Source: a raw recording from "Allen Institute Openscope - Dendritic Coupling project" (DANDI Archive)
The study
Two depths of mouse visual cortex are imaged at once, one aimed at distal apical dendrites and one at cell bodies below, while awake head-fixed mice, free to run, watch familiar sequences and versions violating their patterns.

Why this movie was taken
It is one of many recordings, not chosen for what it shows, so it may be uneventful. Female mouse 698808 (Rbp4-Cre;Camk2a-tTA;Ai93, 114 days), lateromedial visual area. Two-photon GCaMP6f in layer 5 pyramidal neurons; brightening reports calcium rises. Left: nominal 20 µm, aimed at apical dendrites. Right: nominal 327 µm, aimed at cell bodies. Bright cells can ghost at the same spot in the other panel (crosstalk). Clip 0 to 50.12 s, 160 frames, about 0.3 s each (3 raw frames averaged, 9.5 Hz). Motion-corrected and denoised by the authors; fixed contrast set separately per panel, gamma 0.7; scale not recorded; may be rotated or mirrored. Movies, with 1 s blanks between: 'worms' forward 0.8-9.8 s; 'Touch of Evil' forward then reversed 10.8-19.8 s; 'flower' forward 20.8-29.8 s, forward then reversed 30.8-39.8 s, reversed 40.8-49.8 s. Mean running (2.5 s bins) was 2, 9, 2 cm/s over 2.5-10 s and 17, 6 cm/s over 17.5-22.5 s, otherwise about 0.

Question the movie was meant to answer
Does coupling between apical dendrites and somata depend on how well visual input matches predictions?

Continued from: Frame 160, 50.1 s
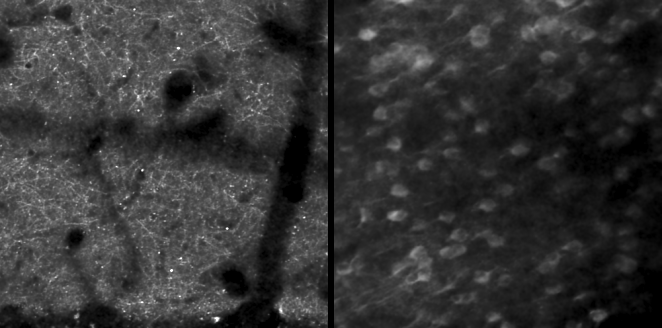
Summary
Layer 5 pyramidal neurons integrate input at deep somata and through tufts near the pia. Spikes travelling up the trunk can meet tuft input, and together they promote dendritic calcium spikes and bursting. GCaMP6f reports the resulting calcium, not voltage.

Here the somata fired sparsely, in brief bouts that passed between cells. Small groups coincided near 4.1, 8.5, 21.1-21.4 and 29.0 s, most broadly at 21.4 s, just after 'flower' began and while the mouse was slowing. Proximal processes usually brightened with their somata and faded sooner, consistent with faster clearance in thin compartments. Dendrite segments near the pia lit briefly at 4.1, 6.3, 6.9, 7.6, 8.5, 14.5, 15.8, 18.3, 19.9, 20.8-21.1, 26.5 and 29.0 s, and none clearly after 29.3 s, when deep activity also fell. Many somatic bursts, including those at 23.3 and 37.2 s, had no visible tuft partner. In V1, about 40% of layer 5 somatic events fade before the tuft [PMC6974354], and many tufts here may lie outside the field.

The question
This movie does not show whether coupling depends on prediction. It does give one good candidate for soma-tuft association: the round soma and two dendrite segments were active together at 4.1, 8.5 and 21.1 s, always during forward movies, so coupling in this pair was never tested by a violation.

Dendritic events occurred in both halves of 'Touch of Evil', before (14.5 s) and after (15.8, 18.3 s) the likely switch. None occurred in the second and third showings of 'flower', forward or reversed, so their absence does not track reversal. Stillness alone does not explain it either: in this mouse's same field two days earlier, at a nominally shallower 10 µm, dendrites were often active with no running. Single presentations prevent a comparison. In V1, neither visual stimulation nor running altered this coupling [PMC6974354], but prediction was not tested there.

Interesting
1. The round soma and two separate segments were active together in all three of its bouts and apart in none. In another recording of this field a week earlier, the second segment's counterpart again lit with both strong bouts of the same soma; the first segment's did not. They probably belong to one neuron, though shared input is not excluded. Confidence is moderate to high for the second segment and moderate for the first. Event-triggered averages over the sessions, then a z-stack or single-cell fill tracing the trunk, would test this.

2. Some branches joined only one bout. Two segments bright at 8.5 s were silent at 4.1 and 21.1 s, and a fork lit with an upper-edge neuron at 14.5 s but not when it burst as strongly at 18.6 s. Either other cells own these branches, or calcium entry varied between bouts. Confidence is high for the difference, low for its cause; in V1 sibling tuft branches were highly correlated (r about 0.92) [PMC6974354], which favours other owners. Tracing the branches, then comparing them while inhibiting dendrite-targeting interneurons, could separate these.

3. Two upper-group somata lit up together by 27.4 s, peaked at 27.7 s, then diverged. The first fired again at 35.9 and 45.4-45.7 s while its partner stayed silent. Chance or shared input is therefore likelier than a strong direct connection. Confidence is low to moderate. Shuffled event correlations across the session would test chance; paired recordings or single-cell photostimulation would test connection.

